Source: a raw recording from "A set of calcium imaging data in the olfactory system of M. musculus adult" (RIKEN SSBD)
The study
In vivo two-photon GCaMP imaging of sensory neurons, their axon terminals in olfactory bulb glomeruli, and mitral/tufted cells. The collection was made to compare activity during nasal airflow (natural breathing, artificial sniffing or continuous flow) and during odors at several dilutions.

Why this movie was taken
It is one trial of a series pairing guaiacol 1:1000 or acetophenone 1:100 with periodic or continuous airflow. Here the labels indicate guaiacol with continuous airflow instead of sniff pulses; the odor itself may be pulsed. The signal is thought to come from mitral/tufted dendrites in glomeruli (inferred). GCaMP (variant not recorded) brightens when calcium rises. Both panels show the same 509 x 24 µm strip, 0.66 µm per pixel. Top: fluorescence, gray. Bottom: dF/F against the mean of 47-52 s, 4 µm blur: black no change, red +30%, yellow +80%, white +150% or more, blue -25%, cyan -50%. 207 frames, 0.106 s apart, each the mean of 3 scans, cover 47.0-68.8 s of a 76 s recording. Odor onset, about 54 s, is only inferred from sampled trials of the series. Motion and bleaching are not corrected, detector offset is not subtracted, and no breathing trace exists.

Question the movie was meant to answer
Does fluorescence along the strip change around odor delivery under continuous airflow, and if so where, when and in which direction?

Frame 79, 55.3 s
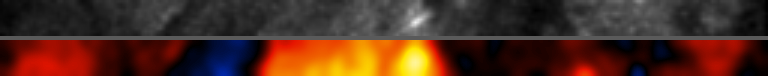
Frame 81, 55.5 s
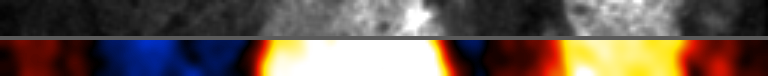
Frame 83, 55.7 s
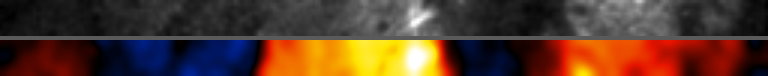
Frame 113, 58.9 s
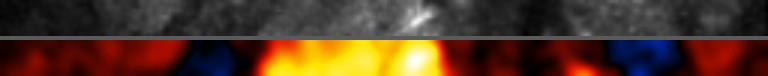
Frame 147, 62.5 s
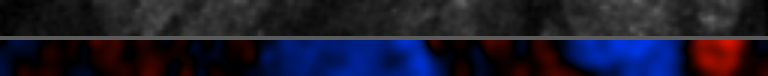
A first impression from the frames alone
The undershoot builds during the odor train and starts on one side of the glomerulus. The notes place the undershoot after bursting stops. The frames show negative troughs appearing earlier: the half bordering the sustained patch is below its mean at 57.6 s, at 58.9 and 59.4 s, and more deeply and widely at 60.0 s, before the last burst. The half toward the mid-strip lags behind. Suppression therefore seems to accumulate from pulse to pulse, so the fall in burst peaks (notes: about 145% to 58%) may partly reflect a sinking floor as well as smaller bursts. Cumulative calcium-activated potassium current, growing periglomerular inhibition or loss of tonic sensory input could each do this. The one-sided start would favour something local, but this is inference.

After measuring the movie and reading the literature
Sinking dips between bursts; accumulating suppression not shown
During a train of guaiacol-driven bursts the dips between bursts do sink below the starting level in part of one glomerulus, but in this trial and its replicate shrinking calcium pulses on an already lowered floor explain this without suppression that keeps growing, whereas one trial with periodic airflow does favour some growth.

Two tests went against a simple reading. The periodic-airflow guaiacol trial favours accumulating suppression in 8 of 8 fits, and edge spill only weakly passes an independent check outside the odor period.

Guaiacol drives ten calcium bursts, about 0.6 s apart, in the brightest glomerulus. The first reader saw dips between bursts fall below baseline before bursting ended, first on one side, and proposed suppression accumulating pulse by pulse. The pixels partly agree. Core troughs go from +0.05 to -0.21 and are negative from the third burst; the left half stays positive until the train ends. Both features recur in 5 of 5 other movies of the same field. From the third trough the decline is significant in only 1 of 3 guaiacol trials, and in this trial the troughs hardly exceed pre-odor minima.

Indicator signal has not fully decayed when the next burst begins, so smaller bursts leave lower troughs. In this trial each trough sits at 18-25% of the preceding peak above the post-train minimum, without trend. With burst sizes and transient shape left free, a floor already lowered beats a ramp in 16 of 16 variants over the two continuous-flow trials; adding a ramp gains at most a few BIC units. Simulated ramps and 1.5 s accumulations were detected in 10 of 10 runs, with one false ramp in five fixed-floor runs. The trough fall is at most 11-19% of the peak fall, so mostly the bursts shrink. Burst 1 is excluded; its slow decay suggests that the floor may form during the first cycle or two. Growth at that stage is not excluded.

The left floor is shallower; a later start was not shown. Left pixels fit as core plus a weakly adapting edge structure fading over about 33 um in 6 of 6 movies, but a real gradient across the glomerulus fits as well. Cause and mechanism are untested.

Could processing produce it? Averaging three scans into 0.106 s frames blunts peaks and troughs, and 5.7 frames per cycle makes trough depth alternate. Display smoothing can spread edge signal a few micrometres, not 33. Unsubtracted offset would shrink all changes, but first-burst peaks are equal on both sides (2.46, 2.36). A baseline about 0.1 too high in this trial contributes. Bleaching and motion are minor.

The nearest opened paper, PMC8059884, already reports adaptation and suppression across inhalations. What remains is the floor's time course in one glomerulus. The source paper could not be read.

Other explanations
A. Cumulative suppression (K current, growing periglomerular inhibition, fading tonic input). For: trial 55, 8 of 8 variants; raw decay of burst 1 in 53 core (2.36, 1.75, 0.95, 0.35, 0.05) is slow if the floor is already -0.47, and from its second sample resembles burst 10 (0.79, 0.30, -0.09, -0.32) only if its floor is near 0 (inference), so the floor may form over the first cycle or two; acetophenone troughs deepen to about -0.6. Against: 53 and 54 after burst 2. As continued growth in 53/54 about 25%; in 55 about 65%.
B. Sinking floor explains falling peaks. Trough fall is at most 11-19% of peak fall over 3 trials x 3 regions, before decay residual is removed. Major cause: about 5%; small contribution possible.
C. One-sided local inhibition. Not excluded; a graded difference in adaptation fits too. No timing difference was shown. About 15%.
D. Bleaching or motion: flat non-responding strip, sub-pixel shifts; pre-odor core slope -0.008/s could add about -0.05. Main cause about 5%.
E. Baseline overestimated: the 53 core is at about -0.1 just before odor, so part of "below mean" pre-exists; a real minor contribution.

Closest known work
Nearest, opened in passages: PMC8059884, glutamate and calcium imaging of mitral/tufted glomeruli over repeated inhalations: adapting, facilitating, suppressive and biphasic responses, stronger adaptation at high concentration, suppressive calcium responses nearly always with reduced glutamate. Same: adaptation plus suppression across inhalations. Left as new: only the separation of burst size from floor within one glomerulus, in one field of view.
PMC6597857 (opened in passages): single inhalations at 0.25 Hz; suppression rare and its detection depends on baseline activity.
PMC3610170 (opened): mitral/tufted population dynamics; passages returned say nothing on undershoot.
PMC4585128 (opened, no matching words): abstract and title tie glomerular habituation to reduced peripheral input; 30 s odor, wide field.

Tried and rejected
Exponential-kernel fits: a check ranks step over ramp and over a 1.5 s accumulation in 53/54, but floors went below the observed minimum, step+ramp was 2-5 BIC better with a rising floor, and in 55 the 1.5 s accumulation was slightly preferred; replaced by a free-form kernel. Including burst 1 worsens the fit (rms 0.058 vs 0.026), so it is left out; this also removes the cycle in which a floor could form. With burst 1, left-half ramp equals or edges step. Trough-on-peak regression (core slope 0.14-0.17) fits residual decay but cannot separate models. My first draft called the one-sidedness mixing at 85%; the cross-window test did not support that strength. Not run: glutamate imaging, GABA block, other train lengths (not in this dataset).

